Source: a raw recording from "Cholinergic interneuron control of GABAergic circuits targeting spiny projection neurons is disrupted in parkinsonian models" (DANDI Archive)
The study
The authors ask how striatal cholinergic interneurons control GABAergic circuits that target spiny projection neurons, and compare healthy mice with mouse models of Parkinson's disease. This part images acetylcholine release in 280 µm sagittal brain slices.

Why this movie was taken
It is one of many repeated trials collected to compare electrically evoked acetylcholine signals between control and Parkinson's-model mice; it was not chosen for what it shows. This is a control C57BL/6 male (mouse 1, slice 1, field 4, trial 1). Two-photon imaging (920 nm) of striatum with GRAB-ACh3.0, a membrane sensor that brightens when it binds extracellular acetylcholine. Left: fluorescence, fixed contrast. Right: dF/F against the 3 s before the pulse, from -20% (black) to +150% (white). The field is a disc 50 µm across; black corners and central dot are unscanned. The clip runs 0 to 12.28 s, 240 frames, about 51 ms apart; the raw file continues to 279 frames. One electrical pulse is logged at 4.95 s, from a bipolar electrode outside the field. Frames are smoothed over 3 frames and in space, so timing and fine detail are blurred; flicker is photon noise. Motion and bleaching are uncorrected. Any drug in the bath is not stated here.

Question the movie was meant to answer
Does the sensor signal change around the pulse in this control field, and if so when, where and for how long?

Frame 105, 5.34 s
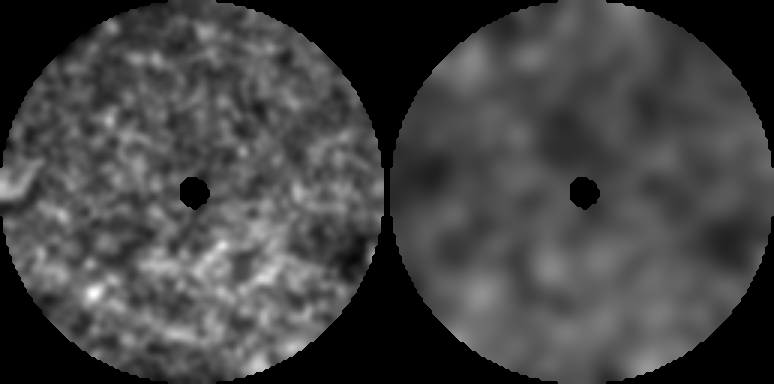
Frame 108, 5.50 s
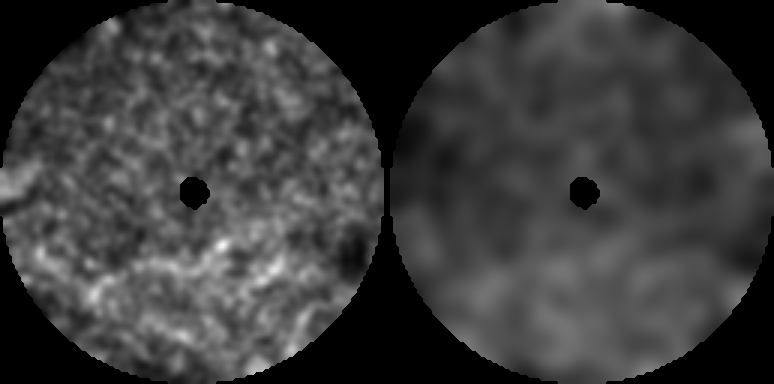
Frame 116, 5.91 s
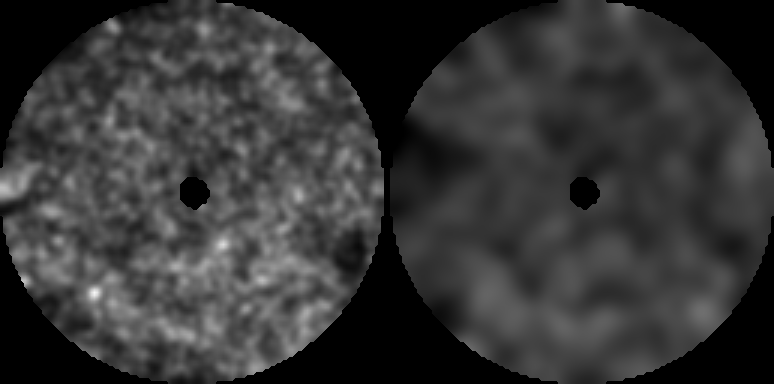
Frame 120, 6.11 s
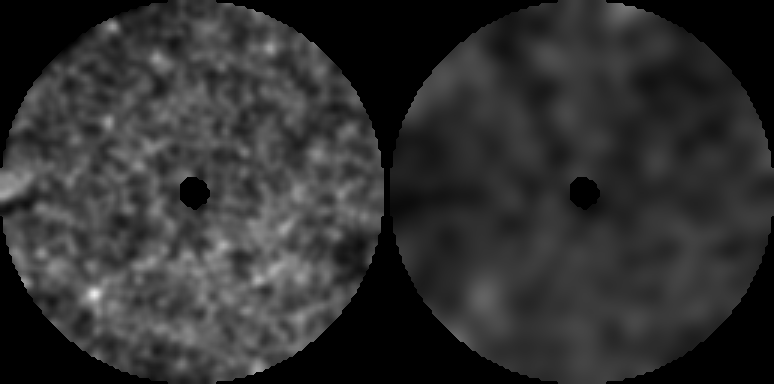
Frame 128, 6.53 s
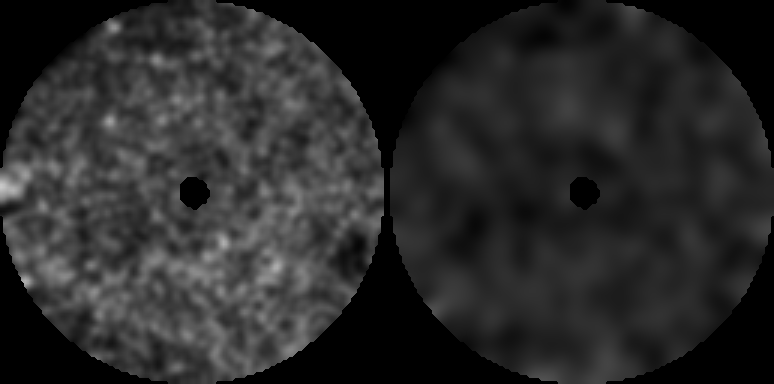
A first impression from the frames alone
Acetylcholine decay stalls near 20-25% dF/F, then speeds up again. Seen: typical dF/F falls quickly to about 20-25% by 5.5 s, flattens to about 5.75 s, still holds about 16-18% at 5.9-6.0 s, then drops to 11-12% at 6.11 s and about 4% at 6.53 s. Three other control fields in the study were at about 5% or less by 5.91 s. Known: acetylcholinesterase clearance followed by sensor unbinding should give a decay that only slows, not one that pauses and then accelerates. Inference: extra acetylcholine was supplied about 0.5-1 s after the pulse, perhaps by unsynchronised rebound firing of cholinergic interneurons after a GABA-mediated pause (pause and faster firing after a neighbour's spike: PMC7547109). The shoulder is small and comes from one trial, so a brief defocus or baseline fluctuation remains possible.

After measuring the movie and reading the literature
Acetylcholine signal pauses partway through its fall
In 1 of 6 movies examined, from a control mouse brain slice, the acetylcholine signal after one electrical pulse fell, almost stopped falling for about half a second and then dropped quickly, which suggests, but does not prove, that acetylcholine was still being released up to about a second after the pulse.

The decisive test, the other two trials of this field, could not be run, and the shoulder is absent from all five other movies. What follows concerns one trial in one control field (1 of 6 movies).

Striatal cholinergic interneurons release acetylcholine that esterase removes within a few hundred milliseconds, so after one pulse the sensor signal should fall ever more slowly. Here it drops from 77% to 26% by 5.5 s, creeps to 19% by 5.9 s, then falls to 7% by 6.27 s. The decay rate runs 2.4, 0.75, 2.8 per second, and 20 of 21 blocks fall faster after the shoulder than during it, against 9 of 21 in another field of the same mouse. No noise-added, ever-slowing decay reproduced this in 400 simulations; the same test could detect an injected shoulder in every movie but the five others gave p from 0.03 to 0.76. On one earlier test the lower band alone stayed within noise.

Motion, focus, gain and saturation do not explain it. Smoothing over three frames is too short to make it, and nothing was projected or averaged across trials.

'Whole disc' needs a qualifier: the upper field plateaus near 20%, while a lower band is brighter and slower from the start.

Using four other transients as release kernels, this movie needs 25-48 units of release at 0.2-1.1 s beside 75-87 prompt units; the others need 0-14. A later local event in this field clears within half a second. Late acetylcholine release is therefore the best reading, but it is inferred.

Its cause is untested. Rebound firing after a pause of about 300 ms is published for these cells (PMC7547109). A gap before the late release appears only in the upper field and only if clearance is taken as 3 per second. Repetitive firing or prolonged axonal release fits as well. Chance release also remains: this is the only movie of six with a detected spontaneous event (10.94 s), although that event covered three blocks and hardly matches the later shoulder's map.

The source paper describes a return to baseline within a few seconds with similar kinetics, from three averaged trials; no shoulder was found in the passages read, and Figure 7b was not viewable. The nearest opened paper, PMC7547109, shows spikes; what remains new is a late plateau in measured acetylcholine after one pulse, in one trial. Searches found no such report. If the field's other trials repeat the latency, it is an evoked late phase; if not, probably chance.

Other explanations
1. Repetitive firing or prolonged release in locally recruited cholinergic axons (about 35%, a subtype of late release). For: continuous source in the lower band (83-94 from 5.14 s at assumed clearance 3/s) and patches peaking at different times (upper right 5.6 s, upper left 5.75 s). Against: no spikes; 0 of 5 other movies.
2. Pause-rebound firing (first reader's mechanism, about 25%, a subtype). For: upper field source -5 at 5.14-5.3 s, then 48-57 at 5.45-5.75 s, about -1 at 6.05 s (base SD 12.5); pauses of about 300 ms published. Against: the gap disappears at clearance 4-5/s, is absent in the lower band, 0 of 5 other movies; single evoked spikes elsewhere delay the next spike to about 0.6 s, so timing alone does not discriminate.
3. Chance spontaneous release on the tail (about 15%, also late release but not evoked). For: this is the only one of six movies with a detected spontaneous event (10.94 s, 7.6% fieldwide, up to 36% locally; 1 in 9.3 s of quiet time here, 1 in about 45 s overall), so this field is unusual; about 7% chance of one starting in a 0.65 s window at the field's own rate (from n=1). Against: that event occupies 3 blocks and the shoulder the whole disc; map correlation 0.31 at 5.6-5.75 s, 0.03 at 5.8-6.0 s.
4. Uneven slow clearance or diffusion in from outside (about 15%). For: slow lower band. Against: sums of slow decays only ever slow down; inflow from a distant source is not excluded.
5. Motion, focus, gain, drift (about 5%): checks negative.
6. Sensor saturation (under 5%): would flatten the peak (inference).
7. Unstated drug: esterase inhibition prolongs decay but would not by itself make it re-accelerate (inference).

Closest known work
Nearest: PMC7547109 (opened): in slices one interneuron spike pauses neighbours about 300 ms, with rebound firing. Same cell type and similar timing; it measured spikes. Left as new: a late plateau in released acetylcholine after one field pulse, in one trial.
PMC13449880 (opened): GRAB-ACh3.0 in striatal slices, electrical pulses, one-phase decay fits; no shoulder in the passages read.
PMC12871142 (opened): acetylcholine dip-rebound in vivo; slice interneuron rebound only after long trains (20-40 pulses), little after 5-10.
PMC12187130 (opened): burst then 0.6-1.07 s pause of interneurons in slices; firing only.
PMC8827762 (opened): interneuron-dependent second excitation about 20 ms after the first; too early.
Opened papers were read in passages only. Other hits in searches 14-17, 20-22, 27-29 seen as title and opening.

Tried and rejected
Motion/focus (a first version crashed), gain, saturation and repeated frames: none explains it. 
Processing: the clip is smoothed 1-2-1 over 3 frames (about 0.15 s), spatially smoothed and cut from 279 to 240 frames. Symmetric smoothing that short cannot make a half-second plateau followed by a faster fall from an ever-slowing decay; the cut is over 5 s later; single plane, no projection or trial averaging. Unsmoothed data were not available. 
Went against the reading: 0 of 5 repeats; lower band inside noise on one test; upper-right quadrant weak; local re-rises unspecific; no clearance-independent pause; the shoulder's map matches the spontaneous event weakly at first, 0.31; mouse 2's movie gives p=0.027 uncorrected, so the test may be somewhat liberal; movie and time window were chosen after seeing the data.

